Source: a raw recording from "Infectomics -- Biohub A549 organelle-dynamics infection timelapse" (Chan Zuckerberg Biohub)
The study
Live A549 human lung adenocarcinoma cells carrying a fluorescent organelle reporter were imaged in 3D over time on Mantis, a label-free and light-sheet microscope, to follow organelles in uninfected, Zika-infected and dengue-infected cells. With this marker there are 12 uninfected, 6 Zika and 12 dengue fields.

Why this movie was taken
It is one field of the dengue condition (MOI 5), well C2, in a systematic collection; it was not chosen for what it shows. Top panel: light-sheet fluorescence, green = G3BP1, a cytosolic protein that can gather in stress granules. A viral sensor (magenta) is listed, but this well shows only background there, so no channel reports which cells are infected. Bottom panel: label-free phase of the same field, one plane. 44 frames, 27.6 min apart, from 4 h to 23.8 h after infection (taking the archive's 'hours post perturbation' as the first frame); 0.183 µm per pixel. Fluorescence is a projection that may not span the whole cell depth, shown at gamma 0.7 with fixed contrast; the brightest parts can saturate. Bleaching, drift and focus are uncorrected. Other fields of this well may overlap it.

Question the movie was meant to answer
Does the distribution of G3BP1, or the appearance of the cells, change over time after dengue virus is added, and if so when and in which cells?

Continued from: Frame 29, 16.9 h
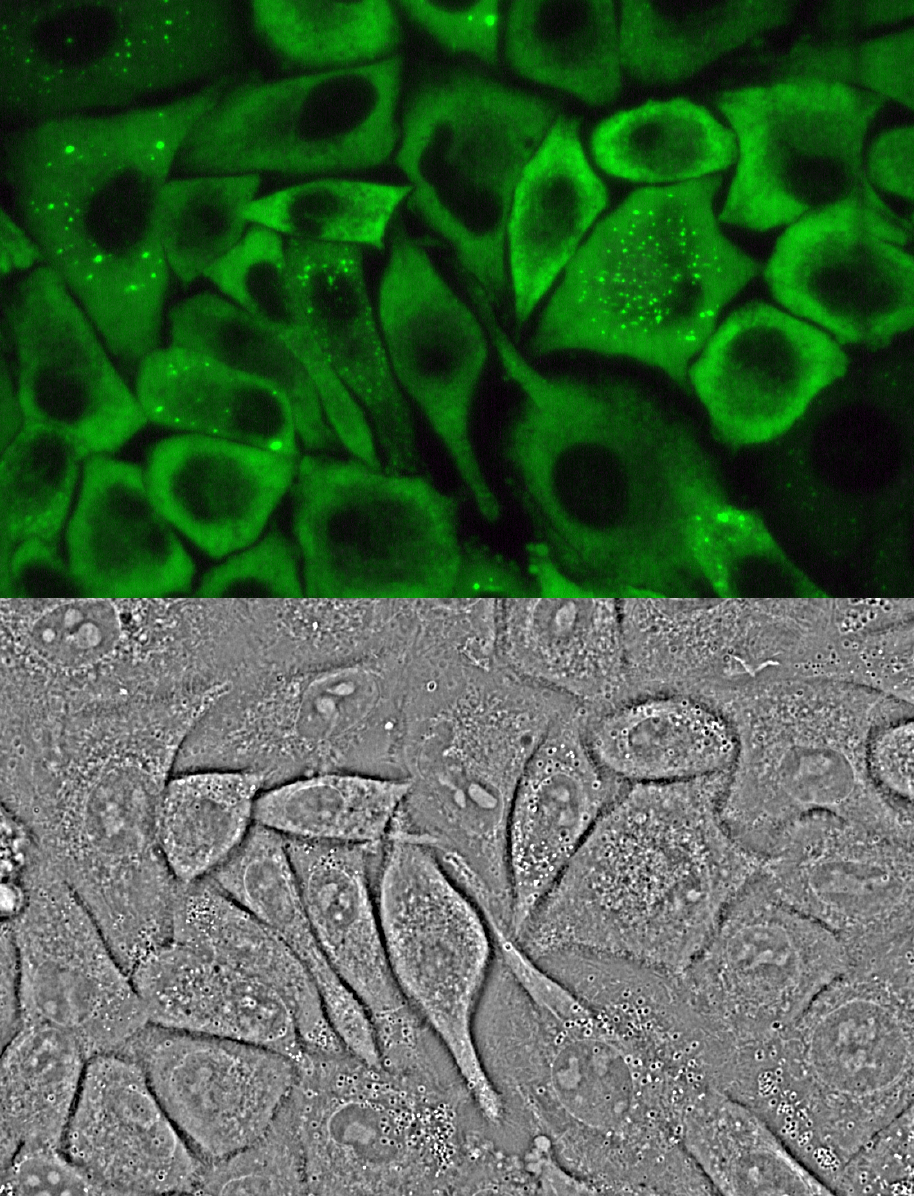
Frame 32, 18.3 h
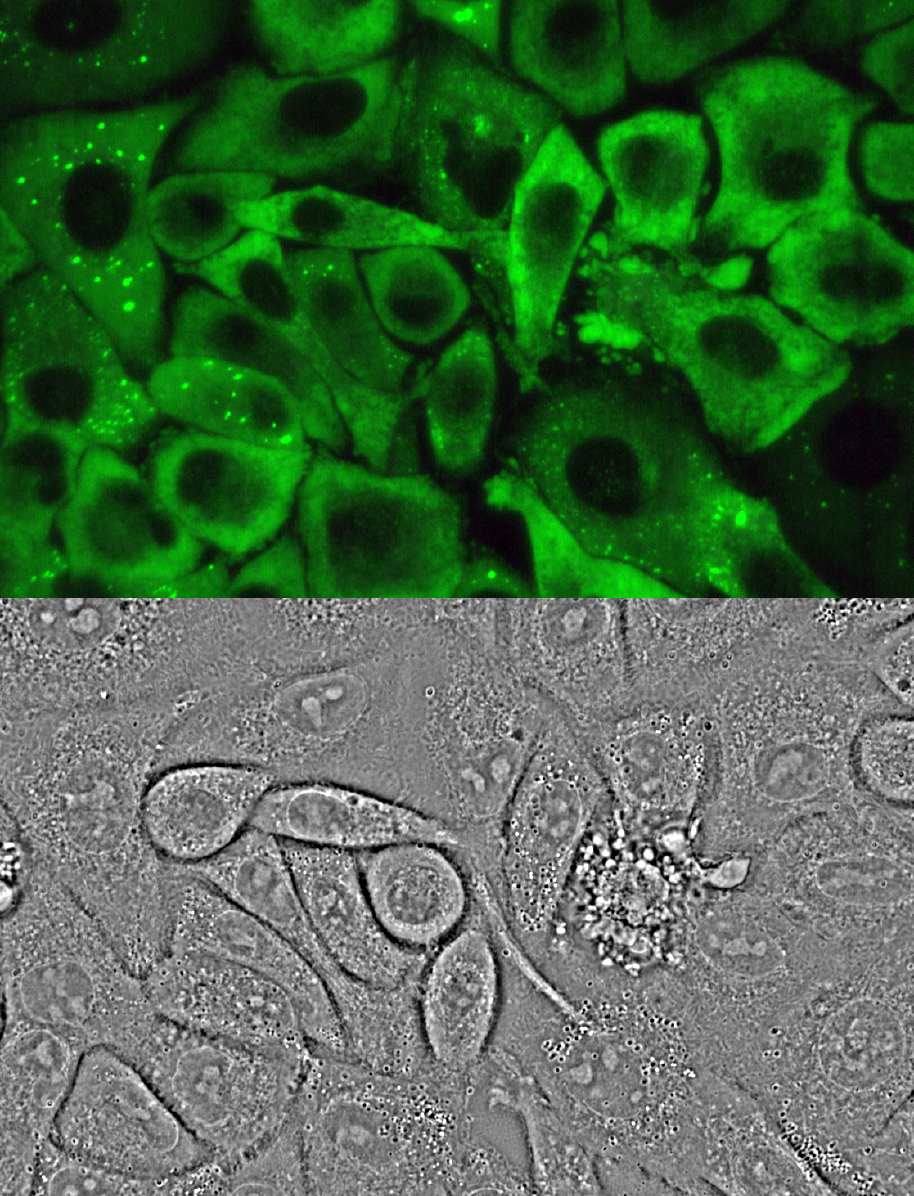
The large right cell, whose G3BP1 granules had formed twice, has died, probably by apoptosis. It is still spread and granular at 16.9 h, but by 17.4 h it has contracted into a mass of refractile blebs. Many blebs still hold G3BP1, so the cytosol was not simply lost by immediate lysis. Prolonged PKR signalling could link its second condensation to death, but one cell cannot show this. Its lower-right neighbour spreads into the vacated space by 17.8 h, probably by lamellipodial crawling, helping to close the sheet.

Condensation continues to spread: the large lower-centre cell becomes granular by 17.4 h, and the top-centre cell with the lobed nucleus shows fine foci by 17.4 h, then a single large G3BP1 patch beside its nucleus from 17.8 h. A left-hand cell follows by 18.3 h. Granules in the narrow central-left cell mostly fade, so dissolution also continues.

The central spindle rounds at 17.4 h and divides by 17.8 h. One daughter carries specks by 18.3 h while its sister stays mostly diffuse, again a cell-specific response.

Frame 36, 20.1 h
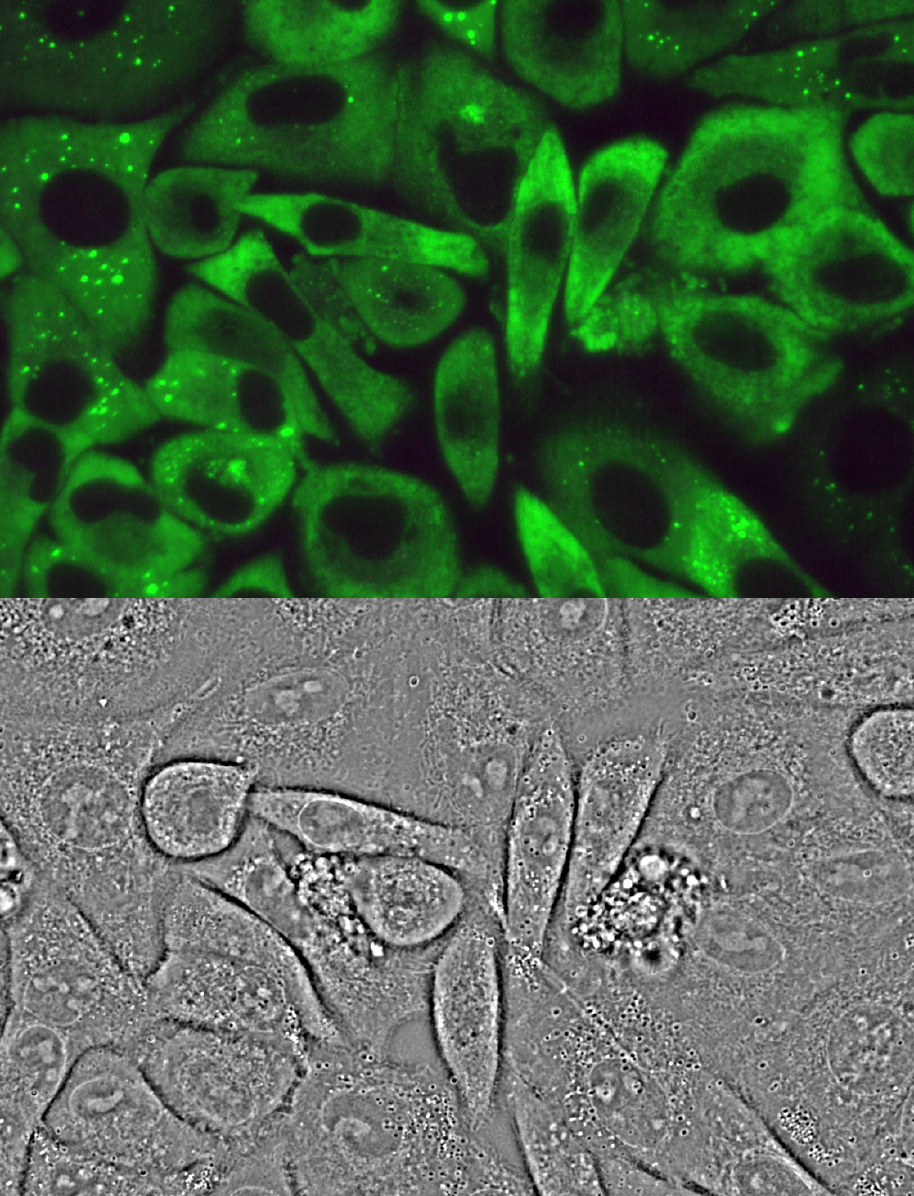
A second cell has died, probably by apoptosis. The narrow cell wedged between the triangular cell and the rounded central daughter is intact at 19.7 h, but by 20.1 h it is a cluster of refractile blebs with only dim G3BP1. It is probably the cell whose granules formed around 16.4 h and then faded, so a granule response again preceded death, though many granular cells survive and infection is unproven.

The recent central daughters now look delayed rather than different. The initially diffuse sister condenses G3BP1 by 19.2 h, about an hour after the other, whose foci persist to 19.7 h and are largely gone by 20.1 h; a depth shift may contribute to that loss. A lower-left cell also becomes granular by 18.7 h, then keeps fewer, larger foci beside its nucleus, as if fusing.

Beside the first corpse, which compacts, a bright neighbour elongates, its tip touching the remains; whether it engulfs them is unclear.

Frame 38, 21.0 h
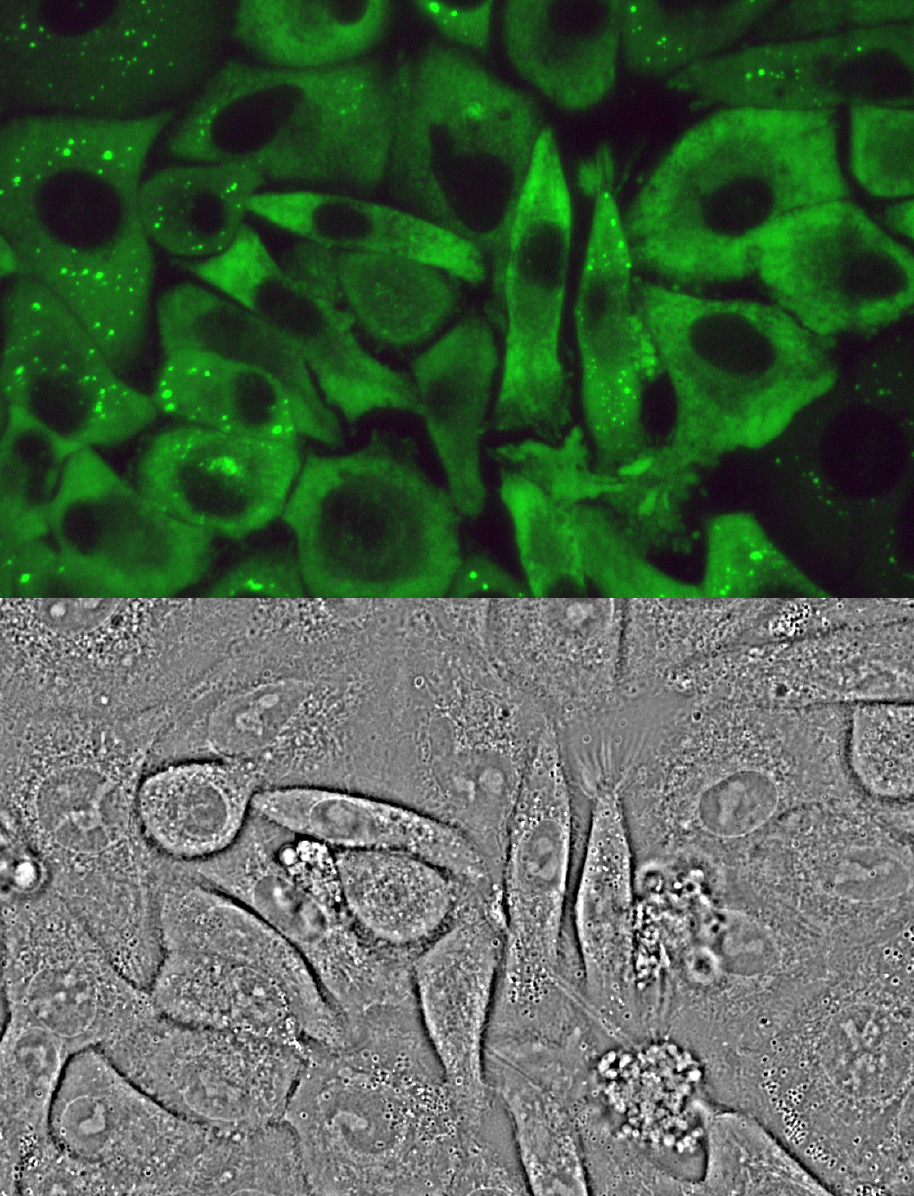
A third followed cell has died, again in an apoptosis-like way. The large lower-centre cell is spread with sparse G3BP1 foci at 20.1 h, but by 20.6 h it is a sphere of blebs still holding G3BP1, and by 21.0 h phase shows a tighter, refractile corpse. All three followed deaths involved cells that had formed granules, yet many granular cells survive, so granules may mark prolonged stress rather than cause death.

Neighbours close the gap quickly. By 20.6 h ragged protrusions reach its edge, and by 21.0 h broad, G3BP1-containing lamellipodia enter the vacated space. The bright cell beside the first corpse elongates past the remains toward this gap, leaving retraction fibres at its rear, so it is migrating rather than clearly engulfing them. It also condenses G3BP1 into many foci between 20.6 and 21.0 h. This is the daughter that carried foci soon after its birth, at 12.3 to 13.2 h, so it too responds repeatedly; death next door could contribute, as could dengue sensing. The small round cell at left gains a few specks too.

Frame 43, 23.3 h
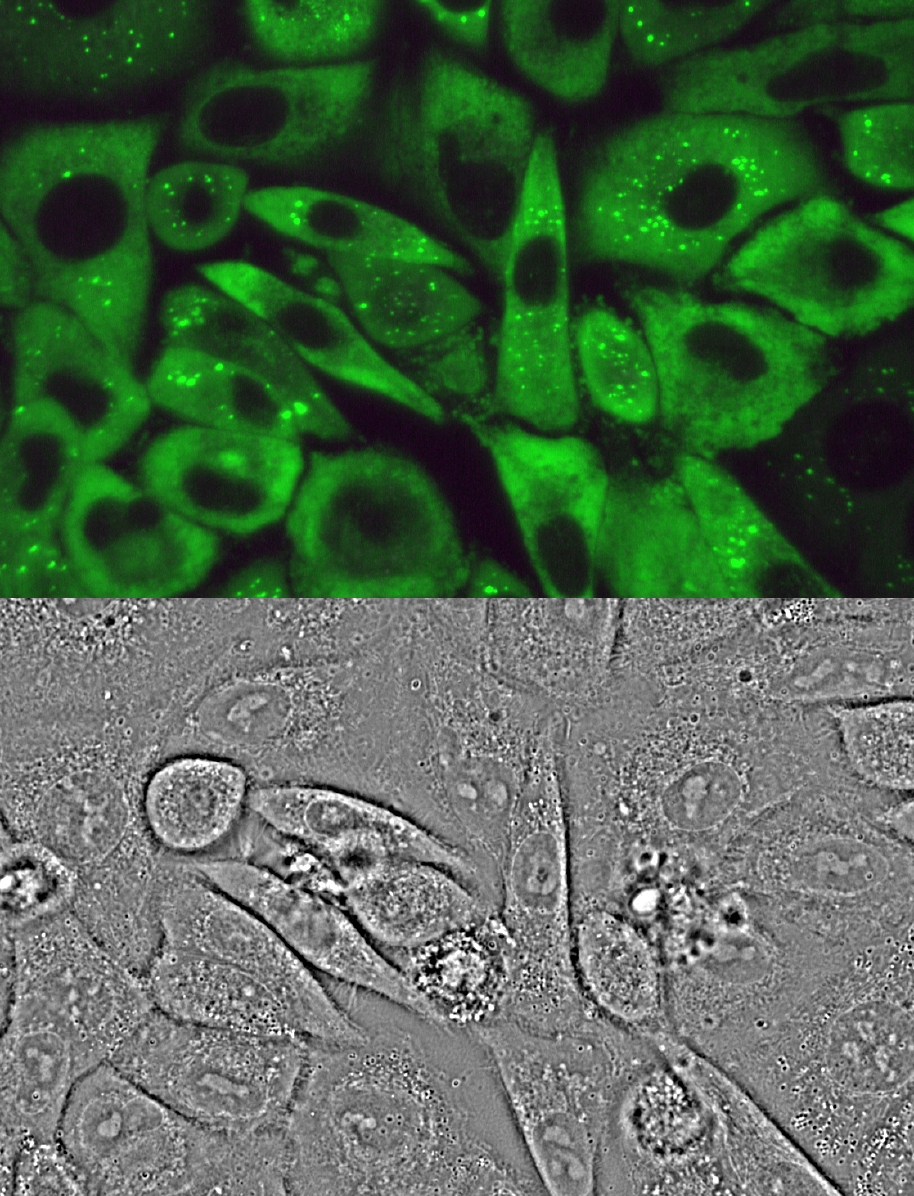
G3BP1 condensation is spreading through the right and centre of the sheet while it reverses at left. The broad upper-right cell is smooth at 21.0 h, shows fine foci by 21.5 h and many by 22.4 h, which enlarge and gather nearer its nucleus, consistent with fusion and inward transport. The tall central spindle follows abruptly at 22.4 h, and a right-edge cell by 22.9 h. In contrast, the large left-hand cell loses most of its foci, probably as translation resumes. Neighbours are out of phase, fitting cell-by-cell stress cycles; dengue sensing remains unproven.

A fourth followed cell blebs and collapses between 21.0 and 21.5 h, probably by apoptosis. It is the lower central daughter, the one of its pair that condensed G3BP1 first, at 18.3 h. Its foci were gone by 20.6 h, so it died about an hour after clearing them, and visible granules do not always immediately precede death. Its surviving sister, cleared by 21.5 h, condenses G3BP1 again by 22.0 h.

Lamellipodia largely fill the third corpse's space by 22.0 h, with the corpse still present in phase. The bright cell that had been migrating toward that gap instead retracts into an oval; its foci become sparse, then abundant again.

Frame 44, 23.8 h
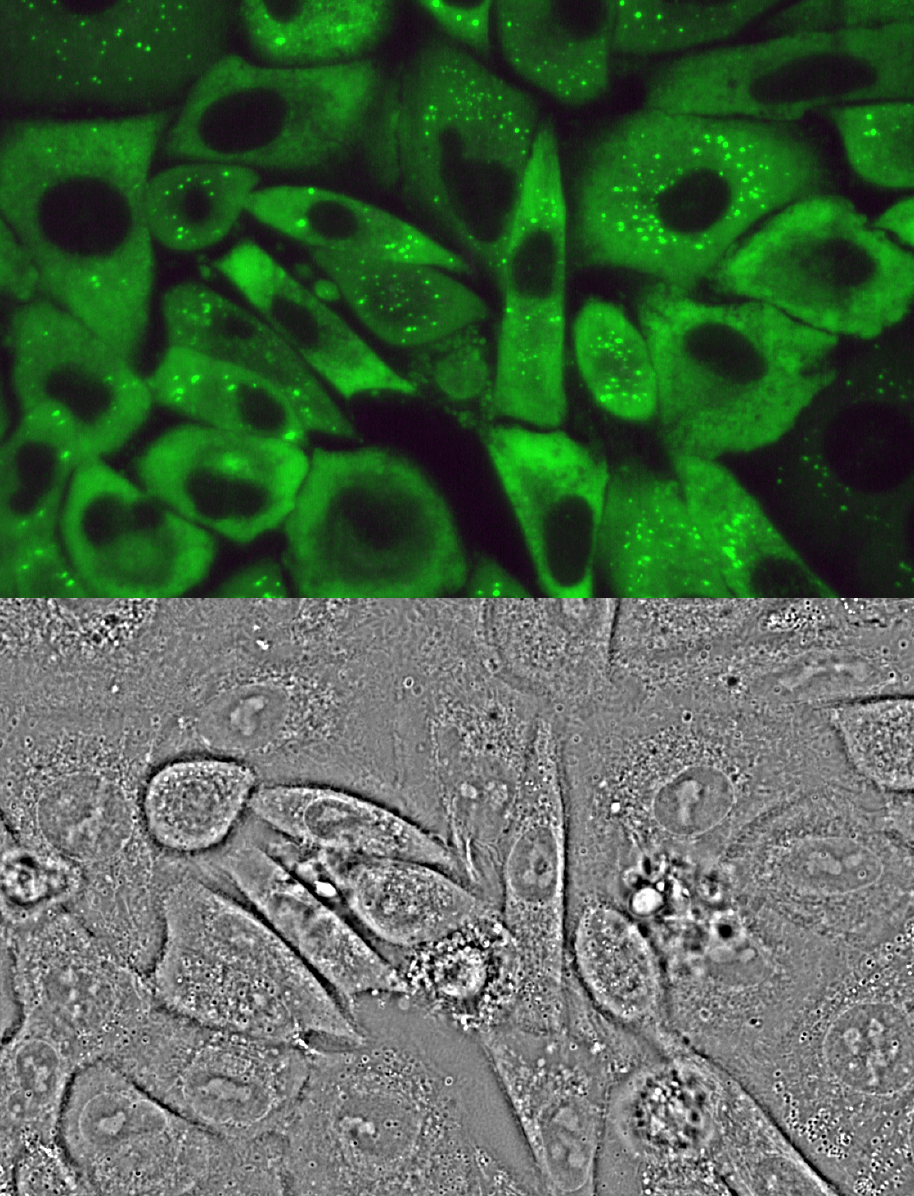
G3BP1 condenses in two more cells as the movie ends. The top-centre cell with the lobed nucleus and its upper-right neighbour are smooth at 23.3 h, and by 23.8 h both carry many foci. The lobed-nucleus cell was also granular near 17.8 h, so it joins several other cells in showing repeated assembly, consistent with cycles of translational arrest and recovery. Foci also appear in the cell that moved over the third corpse, where a depth shift may contribute. The central spindle's foci become sparser, while the broad upper-right cell keeps its set around the nucleus.

The bright, granule-free spindle at left retracts its tapered tail into a blunt end, probably by actomyosin contraction, widening the gap there. No new death or division appears.

Over 20 hours, G3BP1 shifts from diffuse in nearly all cells to asynchronous, reversible condensation in many, mostly after about 11 h, with deaths from about 16 h. Dengue could drive this, but without an infection reporter or the uninfected fields, this movie cannot show it.

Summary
G3BP1 normally disperses through the cytoplasm. When translation initiation stalls, it can condense with untranslated mRNA into stress granules, then disperse as translation resumes. At 4.0 h it is diffuse in nearly all cells, with isolated specks. Two brief granule-like responses appear around 5.8–6.3 h and a weaker one at 7.2 h. The two that stayed in view had cleared by 8.6 h, and one of these cells divided at about 10.9 h. From 10.0 h responses recur cell by cell, and from about 14 h they involve more cells. By 23.8 h many cells hold foci beside diffuse neighbours. Onset usually takes one frame interval, and foci last from about one hour to more than seven. Some become fewer and larger, as if fusing. Meanwhile cells migrate and divide, with followed divisions from 4.9 to 17.8 h. Four followed cells bleb and collapse at about 17.4, 20.1, 20.6 and 21.5 h, probably by apoptosis, and a fifth, mostly out of view at the left edge, by 16.4 h. Neighbours crawl into some of the gaps.

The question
G3BP1 distribution clearly changes. Counted foci per area of cell rise roughly fourfold, from about 35 per 10,000 µm² before 8.5 h (a count that includes background texture) to about 134 after 19 h. The change is asynchronous and reversible, and some cells stay smooth at the end. Appearance changes too, with corpses visible in phase at 23.8 h, whereas rounding at 13.2 h includes ordinary mitosis. Changes in sampled depth make individual counts uncertain, especially around 12.3–13.2 h, but do not explain smooth and granular neighbours in one frame. This movie alone cannot attribute any of it to dengue, because infected cells are unmarked. Comparison fields help: two uninfected fields, both from one well, show no rise (35 to 20 and 32 to 25 over the same spans), while a second field of this well and a dengue field from another well rise about threefold. That ties the late rise to the dengue condition, though with few wells, and does not show which cells are infected. In liver cells, dengue mostly suppresses stress granules and gives only sporadic ones (PMC5225315), so the granular cells could be infected cells or stressed neighbours.

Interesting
1. Condensation can recur. The large right cell forms foci at 11.8 h, clears by 12.7 h and reforms them at 14.6 h. Its lower-right neighbour does so at 11.4 and again by 15.5 h, a central daughter at 19.2 and 22.0 h, and the lobed-nucleus cell from 17.4 h and at 23.8 h. This could reflect cycles of translational arrest and recovery. Recurrence is fairly certain, the mechanism is not. Test with a live translation reporter and PKR or GADD34 loss.

2. Sister cells respond at different times. One daughter shows foci at 12.3 h while its sister stays smooth until 22.4 h; a later pair responds at 18.3 and 19.2 h, and only the earlier responder dies. Unequal inheritance of viral RNA or chance thresholds could explain this. Confidence is moderate, with two pairs. Test by lineage tracking with a viral RNA reporter.

3. All four followed deaths involved cells with earlier foci, but two had lost nearly all of them before dying: the narrow cell and the first-responding central daughter. Prolonged stress may precede apoptosis, but the association is weak because many granular cells survive. Test with a caspase reporter, survival analysis and G3BP1/2 knockout.

